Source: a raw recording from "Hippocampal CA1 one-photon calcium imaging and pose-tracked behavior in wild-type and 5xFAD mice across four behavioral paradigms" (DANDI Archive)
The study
A collection of head-mounted miniscope recordings from dorsal hippocampal CA1 of freely moving mice in three open-field versions and a contextual fear task, made for asking how CA1 cells represent place, movement, objects and context across days, genotypes and treatments.

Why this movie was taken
One recording of many, not chosen for what it shows. Wild-type male H31, 8 months, in a 44 x 44 cm arena with four fixed objects, day 4 of 4. Neurons express GCaMP6s (AAV, CAG promoter; brighter when calcium rises), imaged through a GRIN lens. Left: fluorescence, fixed contrast. Right: local dF/F above each pixel's 30th percentile, diffuse background subtracted, black 0 to white +76.1%; field-wide changes show only on the left. The clip is 59.52 s, starting 32 s into a 10-min session; 169 frames about 0.35 s apart, each averaging 7 raw frames. Pixel 2.53 µm. Rigid motion correction (largest shift 1.7 px), no bleaching correction; compression leaves blocky texture. Scored behaviour: in a corner throughout, mean speed 0-2 cm/s, motionless 57.9-59.0 s; no stimulus. The mouse is not visible; orientation may be rotated or mirrored.

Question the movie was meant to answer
Which CA1 cells show calcium changes, when and where in the field, and does this relate to the mouse's position or movement?

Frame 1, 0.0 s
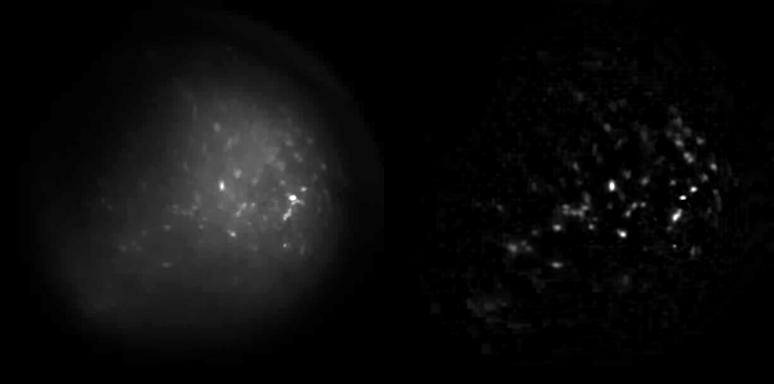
Dorsal CA1 pyramidal neurons pack their somata into a thin layer, seen here through a GRIN lens. CA3 and entorhinal inputs drive them to spike, calcium enters, and GCaMP6s brightens; its slow decay, typically around a second or more, makes each signal a smeared record of recent firing, often a burst. The CAG promoter is not specific to pyramidal cells, so interneurons or glia may also contribute. In exploring mice, many CA1 cells fire at particular places, while during immobility groups can fire together in sharp-wave ripples. The recording asks which cells become active and whether position or movement explains it. With the mouse staying in one corner at 0-2 cm/s, this minute mainly tests activity at rest and can hardly map place fields.

The network is already active. A few compact, soma-sized sources stand well above their own low levels, one near the middle of the labelled region and several grouped toward its edge, while dozens of others are weakly raised. These sources concentrate on one side of the lens, probably where expression and focus are best, over a diffuse glow from out-of-focus tissue. Many cells raised at once could reflect a shared population event or overlapping decays from separate ones; a single frame cannot separate these.

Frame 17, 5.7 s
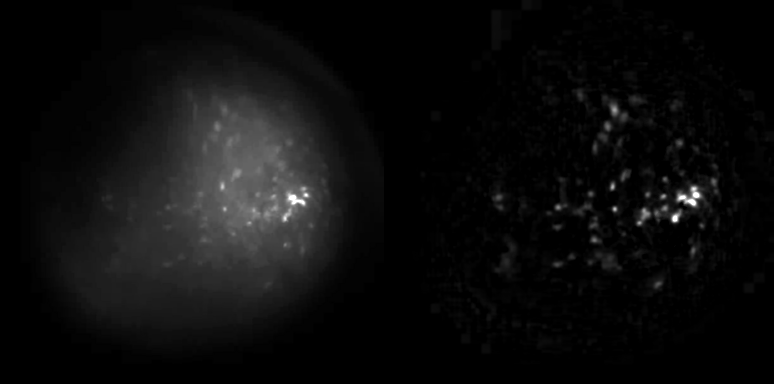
Cells in the CA1 network take turns over these seconds, and several near the lens-edge group then rise together. A pair of sources low in the labelled region brightens by 1.1 s and fades over the next few seconds. Another, higher up, peaks near 1.8 s and is mostly gone by 3.9 s. These rises followed by slower fades fit brief bursts followed by calcium clearance and GCaMP6s decay. The central cell stays bright until about 4.6 s before dimming, long enough to suggest repeated firing.

Between 4.6 and 5.7 s, the edge group strengthens and weaker neighbours join it, along with a string of sources farther away, while others remain low. This selective rise could be a shared event, perhaps ripple-related, but without electrical recording that is a guess, and neighbouring glow or a slight focus shift could contribute. The mouse stays in one corner, so a change of place is an unlikely cause of this turnover.

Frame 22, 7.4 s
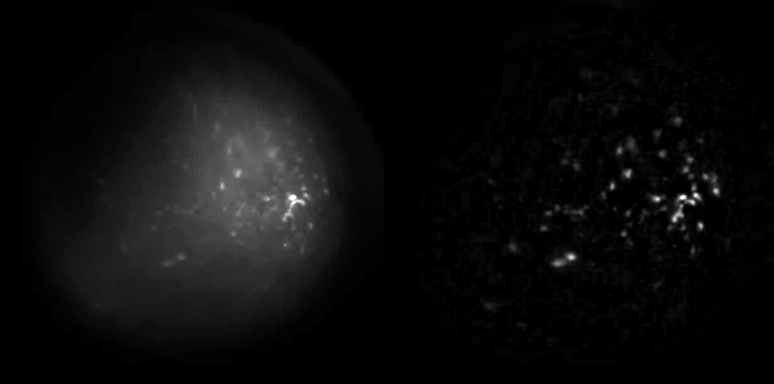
The population event widens, then starts to die away, with different CA1 cells joining in turn. The low pair, probably the one active near 1.1 s, switches on between 5.7 and 6.0 s and stays raised. By 6.4 s a cell near the centre, several above the edge group and others flanking it have also brightened, while the string of sources farther up fades. From about 6.7 s most recruited cells dim gradually, and the edge group loses strength but remains active.

Fast recruitment followed by slower dimming fits clustered bursts and then GCaMP6s decay. Onsets spread over roughly 0.7 s, longer than a single ripple (typically around 0.1 s), so a run of ripples or several separate inputs is more likely than one ripple, although the slow indicator blurs timing. Because some cells fall while others rise, a uniform brightness change cannot explain the pattern. With the mouse still in its corner, movement between place fields is an unlikely driver.

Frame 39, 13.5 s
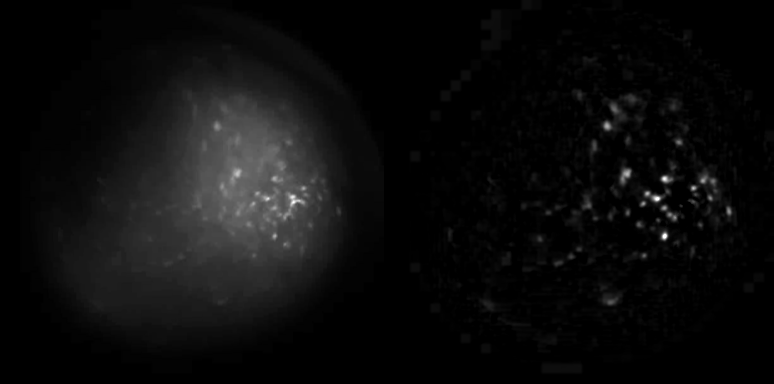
The CA1 population does not settle after the earlier event; activity passes to different cells. By 8.5 s more neurons around the edge group and higher in the labelled region are raised. Part of this rise may be optical: between 7.8 and 8.1 s the whole field, including tissue without active cells, brightens by about 8%, and over 8–10 s the mouse's mean speed rises from 1 to 2 cm/s, so a small movement may have shifted the tissue. The low pair stays bright to about 9 s and is weak by 10.6 s, a plateau that suggests repeated firing rather than one burst.

The edge group loses most of its strength overall, with a partial rebound near 11.3 s, while neighbours on its inner side become prominent. Between 11.3 and 12.0 s, as many other cells fall, one neuron just below the group jumps from a weak signal to among the brightest and stays bright at 13.5 s, which argues for cell-specific firing. By then the cell near the centre that joined at 6.4 s and several others have risen again, possibly another shared event, though focus shifts could add to it.

The mouse stays in its corner, so changing place does not explain this turnover. Changing input, internally generated activity or small movements of head or body could each contribute.

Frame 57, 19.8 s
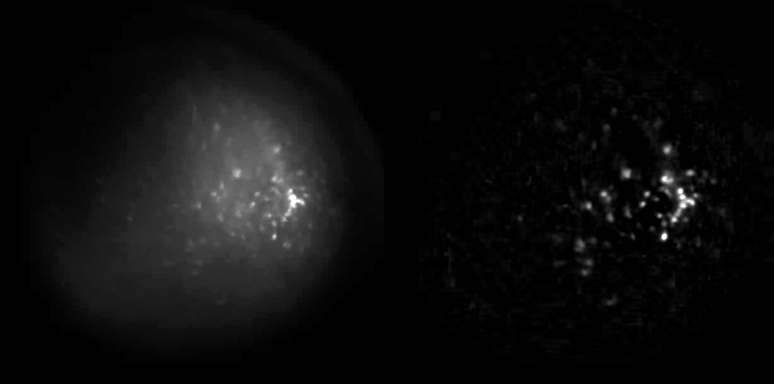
CA1 activity shifts among neighbouring cells and then returns to the edge group. Most higher cells have faded by 14.5 s and several brighten by 15.6 s, but the whole field dims and then rebounds by about 8% between 14.9 and 15.2 s, so a tissue or focus shift may exaggerate that change. A compact cluster just below the edge group strengthens more locally, is active from 16.7 to 18.8 s and is weak by 19.8 s. The outer edge cells begin rising at 17.7 s, and by 19.8 s much of the group is bright, closely packed enough that its signals merge.

The cell near the centre and one at the group's upper inner border fade by 17.7 s and are both strong again at 19.8 s. Their joint return suggests shared input, perhaps an assembly reactivated at rest, though one repeat is thin evidence. The neuron below the group has now been active for about 8 s, and its signal shows how: calcium decays to roughly half by 16.3 s, jumps back at 16.7 s, decays again and jumps at 19.5 s. These are discrete bursts refilling a slowly decaying signal rather than steady firing. That pattern suits a bursting pyramidal cell, but the CAG promoter cannot identify it.

The mouse remains in its corner, so changing location does not explain the turnover.

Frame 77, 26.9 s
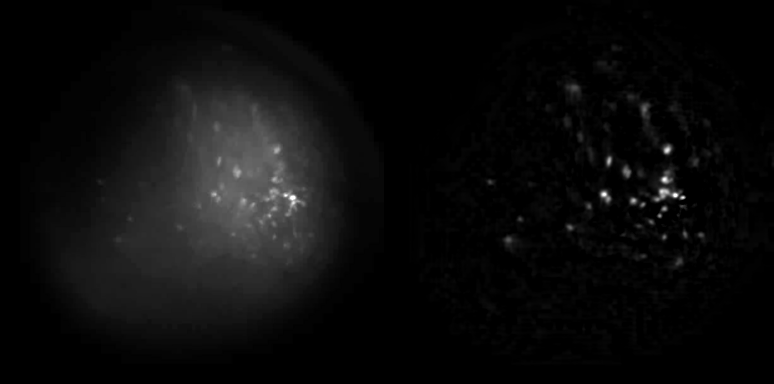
The CA1 network passes activity from the edge group to a small cluster on its inner side, then to cells higher up. The edge group fades by 20.9 s, with a brief partial return at 22.0 s. One inner neuron, also part of the cluster active at 16.7 s, jumps to strong signal at 22.0–22.3 s, an adjacent one follows within about 0.4 s, and both decline through 25.9 s, as expected for near-simultaneous bursts followed by slow GCaMP6s decay. A cell above the edge group that was active near 20 s fires strongly again at 23.4 s.

The neuron below the group receives one last rise at 22.3 s, then fades steadily over the next few seconds. Its roughly 11 s of raised calcium fits a long bout of repeated bursts that ended, rather than constant interneuron activity.

The central cell recovers by 24.4 s, but the upper-border cell does so clearly only at 25.9–26.9 s, weakening my earlier suggestion of a shared assembly. By 26.9 s, neurons beside the border cell and farther inward have brightened. Faint elongated streaks higher up suggest a slight tissue or focus shift, so some of this late rise may be optical. The mouse's unchanged corner still argues against place-driven turnover.

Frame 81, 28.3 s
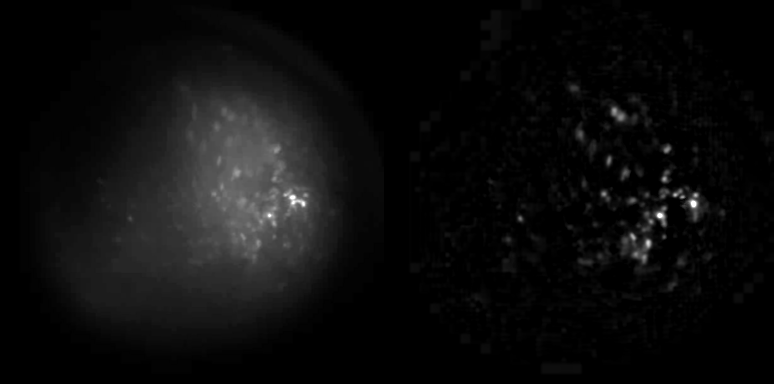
Previously active CA1 neurons burst again together with new ones, while the border cell and the central cells wind down. Those cells dim steadily from 26.9 s but stay visible, as expected for GCaMP6s decay once firing stops. From 27.6 s a chain of neurons below the edge group rises weakly. An outer edge cell joins at 28.0 s, and by 28.3 s that cell, a neuron just below the group, a low cluster and a pair high in the labelled region are all clearly brighter.

The neuron just below the group is the inner one that burst near 16.7 and 22.0 s, so it has now fired three strong bursts 5–6 s apart, with its calcium falling by more than half between them. The outer edge cell and the high pair had also been active before. This is partly a recurrence, not a wholly new set.

The build-up takes about 0.7 s, similar to the spread near 6 s, and fits several closely spaced bursts, possibly ripple-related, better than one synchronous volley. The overall brightness of the field hardly changes, and the rise is confined to these cells and their immediate surroundings, which favours real firing over a focus shift. The mouse remains in its corner, so this switch does not require a new location.

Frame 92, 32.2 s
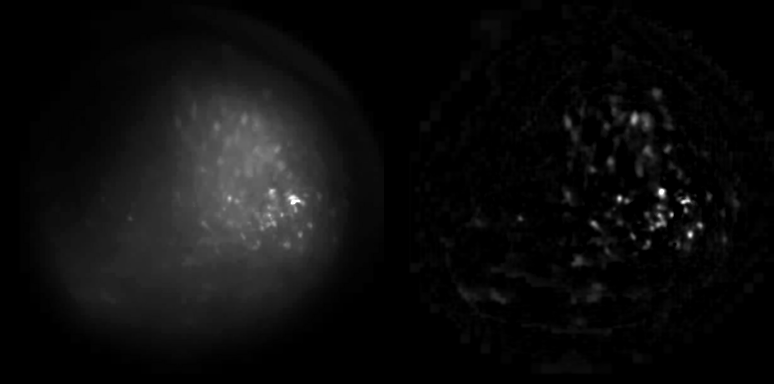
The edge group carries the event begun near 28 s, then fades as CA1 activity moves to neurons beside and below it. Several edge cells join the first outer cell by 29.1 s, and their merged signal stays strong to about 30.8 s, so renewed firing probably sustains it. The neuron just below the group and the low cluster weaken over this time, as expected after their bursts end. A neuron on the group's inner side switches on by 30.5 s and remains bright, showing that recruitment is staggered over seconds, too long for one ripple.

By 31.5 s a cell below the outer edge group appears, and a brighter neighbour joins it at 32.2 s. These compact rises probably reflect firing. The streaks higher up are less certain: they return with diffuse patches far from the labelled cells, suggesting a tissue or focus shift, perhaps from a small head movement. That shift may also exaggerate the edge group's final drop.

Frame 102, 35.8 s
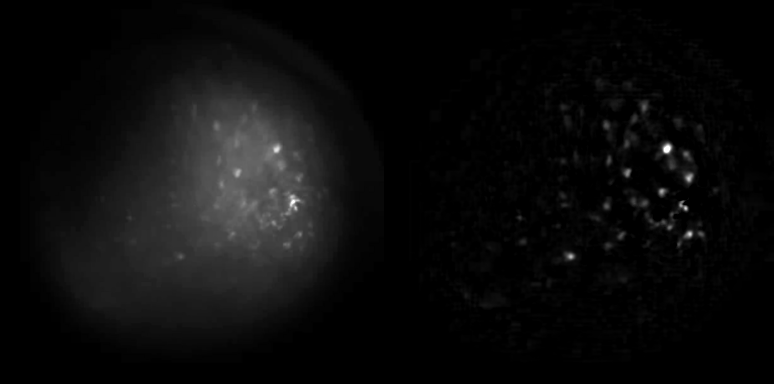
CA1 activity becomes sparse, passing to a few scattered neurons that fire one after another rather than as a group. The cell below the outer edge group peaks around 32.9–33.3 s, joined briefly by a lower neighbour, then declines gradually, as does the neuron on the group's inner side. The cell near the centre switches on again by 34.0 s and slowly dims. Far from the dense region, one neuron is barely visible at 34.0 s, bright at 34.7 s and fading by 35.8 s, as expected for one brief burst followed by GCaMP6s decay. It is the brighter member of the low pair that fired near 1 and 6 s, but this time its partner stays silent, so the two do not always fire together. The cell above the edge group, also active near 20 and 23 s, climbs in two steps, at 34.0 and 35.1 s, so successive bursts are probably adding calcium; a neighbour joins last.

The curved streak higher up peaks near 33 s and thins as the distant diffuse patches fade, consistent with the tissue shift reversing, although a labelled process could contribute. The new compact sources rise as that disturbance subsides, which favours real firing. This quiet stretch includes the only two seconds of the minute so far with a mean speed of 0 cm/s (34–36 s), so sparser firing may go with a quieter mouse, though one instance proves nothing.

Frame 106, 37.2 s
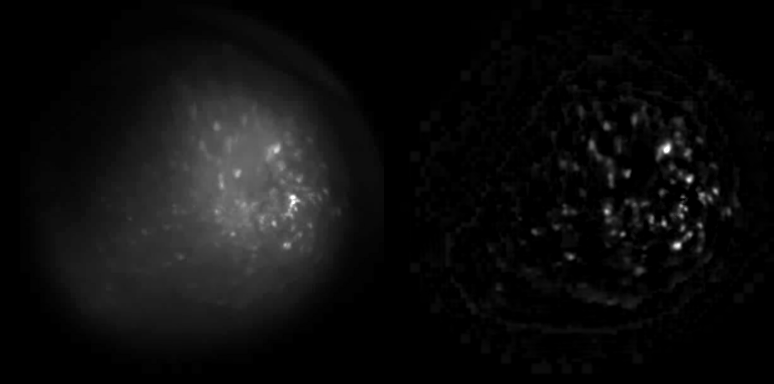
The CA1 network leaves its sparse phase abruptly, but the change is partly optical and comes as the mouse begins to move slightly. Between 36.1 and 36.5 s, within a single frame step, sources beyond the outer edge group, a cell below that group and a scatter of weaker cells far from the dense region brighten, and most hold their signal at 36.8 s. In the same step the whole field brightens by about 9%, including tissue and lens margin without active cells. That cannot be firing of a few cells, so movement of the tissue under the lens or a field-wide change in glow probably contributes. The faint cells at the lens edge are the least certain; the compact cell below the edge group rises sevenfold and more likely fired. The low neuron that fired at 34.7 s keeps fading.

Mean speed goes from 0 cm/s in the previous two seconds to 2 cm/s here. In head-fixed mice, ripples became about 70% rarer when a stationary animal switched to active whisking, while place cells whose field covered that spot fired more (PMC13400744). Movement-related arousal is therefore at least as plausible here as a ripple.

By 37.2 s the outer cluster and the cell above it have weakened, while neurons lower and nearer the centre rise, suggesting a second, more local wave. The curved streak higher up returns at 37.2 s, so a focus shift may still contribute.

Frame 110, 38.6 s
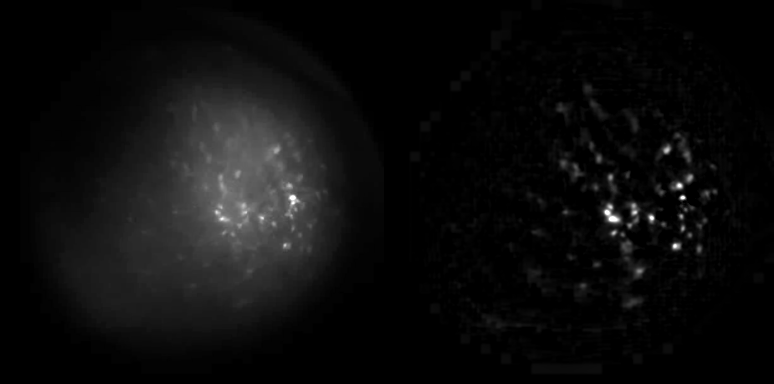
The second wave suggested at 37.2 s develops into strong local recruitment, as CA1 activity concentrates in a compact cluster on the inner side of the dense region. Several cluster cells brighten from 37.6 to 37.9 s, and between 37.9 and 38.3 s one neuron rises from weak to among the brightest in the field. In the same step, two cells in and just above the edge group switch on, and a cell between the two groups follows at 38.6 s.

These staggered, cell-specific onsets suggest bursts in a selected subset spread over about a second, perhaps driven by successive ripples or shared input. The cell above the edge group dims gradually, as expected for GCaMP6s decay, while the low cell stays bright.

Scattered distant cells lose contrast and streaks appear higher up, so a focus shift probably contributes there. It cannot easily explain abrupt rises beside nearly unchanged neighbours. With the mouse still in its corner, this turnover needs no change of place.

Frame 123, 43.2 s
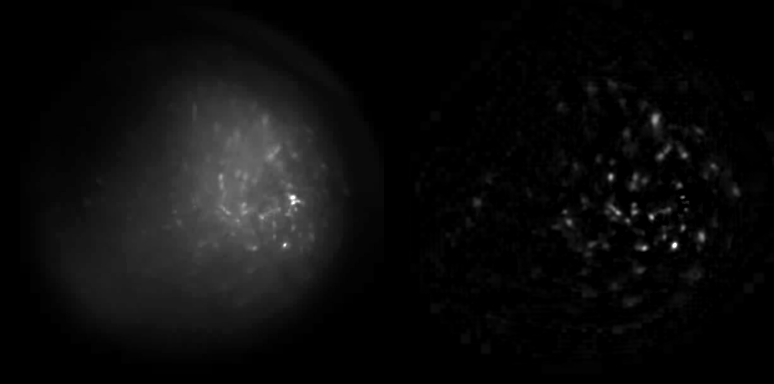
The recruitment around 38 s winds down, and CA1 returns to scattered, cell-by-cell activity. The inner cluster and the cells in and above the edge group dim progressively from 38.6 s. The first step, at 39.0 s, is shared by the whole field, which loses about 6% of its brightness, so the optical change of 36.5 s has probably reversed; the later cell-by-cell fading fits GCaMP6s decay after bursts, perhaps with some residual firing. By 41.1 s these cells are much weaker, though the cluster is still visible.

Between 41.1 and 41.5 s, a neuron above the inner cluster switches on and one below it rises sharply from a weak signal in the same frame step; both then fade through 43.2 s. Their matched timing hints at shared input, but one coincidence cannot establish an assembly. The low cell below the edge group stays bright throughout, now for nearly 7 s. Isolated signals in this tissue fall by half in about 2 s, so repeated firing probably sustains its calcium.

At 43.2 s a neuron high in the labelled region brightens, while weaker sources appear along the outer edge from 42.5 s. Fine streaks within the edge group suggest a small tissue shift, so those outer rises are less certain. The mouse is still in its corner.

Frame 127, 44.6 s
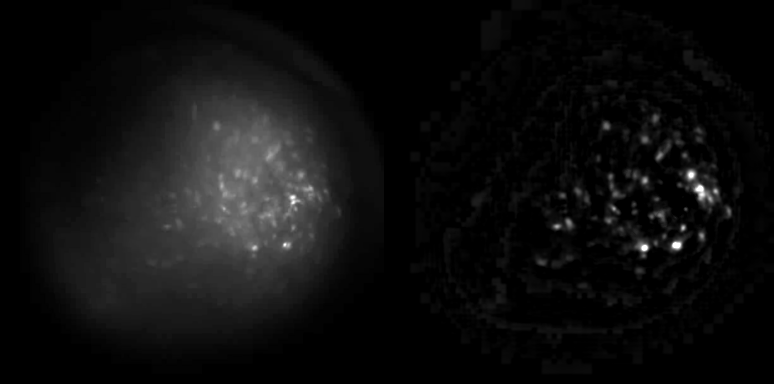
The CA1 network builds a new population event, with a few leading cells followed by a larger group, as the mouse's mean speed rises again to 2 cm/s (44–48 s). A neuron just above the edge group rises at 43.6 s and strengthens through 44.6 s. The cluster beyond the outer edge joins at 44.3 s and is among the brightest sources by 44.6 s. At 44.3–44.6 s a low neuron on the inner side also jumps in brightness, and the persistent low cell brightens and broadens, so a close neighbour may have joined it. The high neuron from 43.2 s dims, so recruitment is selective.

Between 43.9 and 44.3 s the whole field brightens by about 9% in one step, as it did at 36.5 s, so small movement probably shifts the tissue at both times. Weak cells at the lens edge and the low cell brightened at both steps, but the brightest outer-cluster neuron here was nearly silent at 36.5 s. The resemblance therefore does not show that an assembly was reactivated. The leading cell rises before the step, and the strongest compact sources gain far more than the background, so real bursts are likely too.

The spread over about a second favours several bursts over one volley. With slight movement, arousal-linked input is as likely a cause as ripples.

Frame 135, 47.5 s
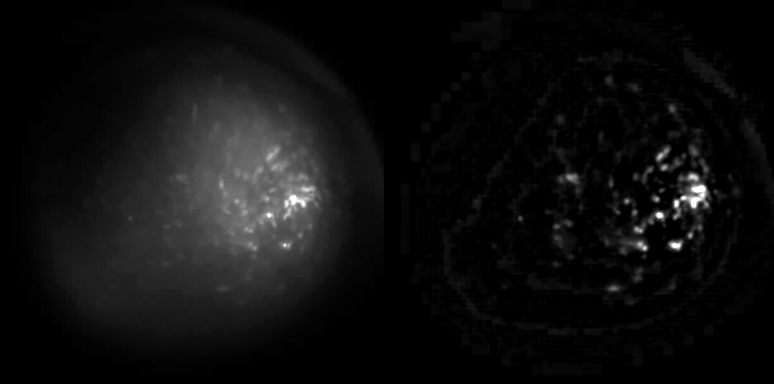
The event that was building at 44.6 s peaks within a frame or so and subsides, before CA1 recruits a different, denser set of cells. The outer cluster, the neuron just above it and the low inner-side neuron dim gradually from 45.0 to 46.4 s, as expected for GCaMP6s decay after bursts. The persistent low cell also weakens slightly but stays bright, now for about 11 s, so firing probably continues there.

Meanwhile an elongated source higher up, possibly two adjacent cells, strengthens by 45.7 s. The inner neuron just below the edge group, which had burst near 17, 22 and 28 s, jumps to strong signal between 45.7 and 46.4 s while its neighbours barely change, which favours a real burst. The outer cluster brightens again by 47.1 s, and at 47.5 s its signal merges with edge-group cells that had been low.

Unlike the steps at 36.5 and 44.3 s, the 47.5 s jump is concentrated on the edge group and the tissue next to it, while much of the rest of the field hardly changes, so shared bursting explains most of it. New streaks low in the region and diffuse patches still suggest some tissue shift. The mouse's mean speed is still 2 cm/s, so a small movement may accompany this recruitment.

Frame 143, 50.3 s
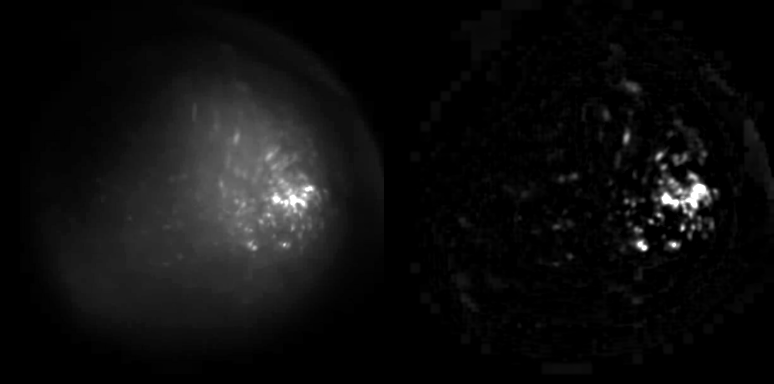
CA1 firing intensifies in the edge group, then spreads abruptly to its inner-side neighbours. The edge group strengthens to a merged peak around 49.2 s, dims slightly by 50.0 s, and several inner neighbours jump to strong signal by 50.3 s. Distant diffuse patches fade during this time while the edge group stays bright, so real firing still looks the better explanation than tissue shift for its rise at 47.5 s.

Other cells follow their own time courses. The neuron just below the edge group that fired near 46.4 s dims gradually, consistent with GCaMP6s decay. An isolated neuron higher up switches on by 49.2 s and persists, while a pair low on the inner side brightens sharply at 49.6–50.0 s. The persistent low cell finally weakens, after about 14 s of probable repeated firing.

Successive recruitment over nearly 3 s suggests repeated bursts, perhaps a run of ripples or sustained shared input, rather than one event. With the mouse still in its corner, a new location is not needed.

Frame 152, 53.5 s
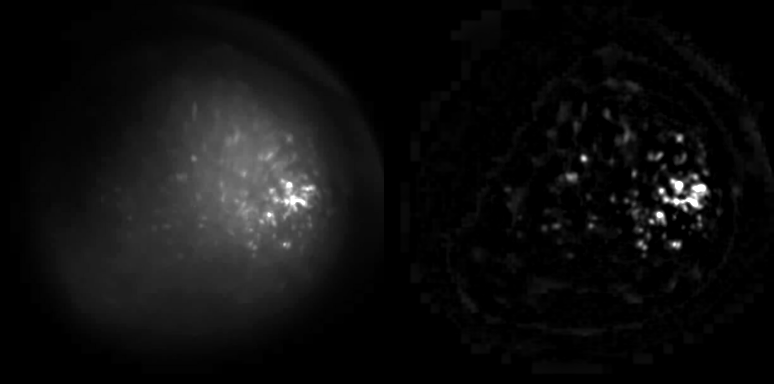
The CA1 event at the edge group is sustained and then begins to break up, while other neurons fire one by one around it. The edge group and its inner neighbours stay merged and bright through 52.4 s. Isolated signals in this tissue halve in about 2 s, so repeated firing probably continues, although the brightest cells exceed the display range and their own ups and downs are hidden. By 53.5 s the innermost neighbours have weakened and separate cells show again, although one on the group's upper inner side has strengthened since about 50.3 s.

The low inner-side pair fades, as expected for GCaMP6s decay. The neuron just below the edge group, last strong near 46.4 s, bursts again at 51.0–51.4 s and stays bright. The persistent low cell, which had faded since 50 s, rises again at 52.8–53.1 s. An isolated neuron toward the sparse side appears at 51.7 s and persists, another lower down peaks near 52.4 s and fades, and one above the edge group joins at 53.1 s. These scattered onsets fit cell-specific firing better than one shared volley.

The isolated higher source from 49.2 s dims into a curved streak by 53.1 s, so a tissue shift or labelled process may contribute there. The mouse remains in its corner.

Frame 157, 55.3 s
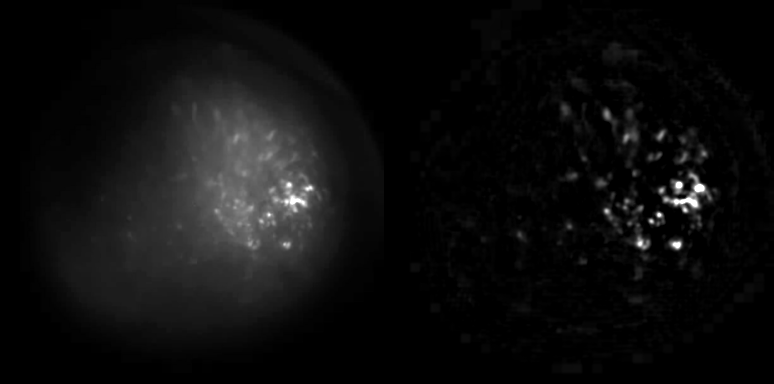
CA1 firing becomes less concentrated in the edge group as cells below it are recruited again. The low inner-side pair brightens between 53.9 and 54.2 s. The long-active cell below the edge group, which had partly rebounded near 53 s, jumps one frame step later, between 54.2 and 54.6 s, to full strength. Both stay bright at 55.3 s, so these cells have probably burst again within about 0.4 s of each other, perhaps on shared input.

The edge group separates slowly into its strongest neurons, as expected if some cells stop firing and GCaMP6s decays while others keep going. The isolated neuron toward the sparse side, the cell above the edge group from 53.1 s and the neuron just below the group all dim, each fitting the end of a bout.

Higher up, elongated sources appear in turn from 53.9 s. Their shape and the fading distant patches leave a tissue shift possible there, but it explains the compact low rises less well. The mouse remains in its corner, with mean speed back up to 2 cm/s over 54–56 s.

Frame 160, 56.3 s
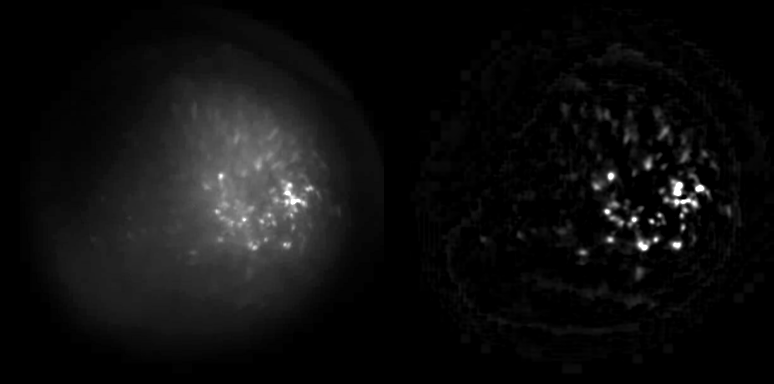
The CA1 network recruits a wide set of neurons toward its inner and lower sides while firing in the edge group thins, and part of this set has fired together before. A cell on the edge group's upper inner side gains a bright, touching neighbour by 55.6 s. Between 55.6 and 56.0 s, a central neuron goes from barely detectable to strongly active, the second member of the low inner-side pair brightens, and a short chain of cells appears below the edge group. More inner and lower cells join by 56.3 s, while the edge group's lower row slowly dims, as expected for GCaMP6s decay after firing slows.

The central neuron and this low inner-side cell are the two that switched on in the same frame step at 41.5 s, and inner-cluster cells from 37–39 s brighten again around them. Nine of the cells recruited near 38 s rise again here, against about three expected by chance, which points to a recurring assembly, though neighbouring glow can make close cells look more coupled than they are.

No large field-wide brightness step accompanies this, so it is mostly firing; faint arcs near the lens border at 56.3 s leave the weakest late rises uncertain. Mean speed is 2 cm/s, as around 37 s, so slight movement or arousal could re-engage these cells as readily as a ripple. The mouse is still in its corner.

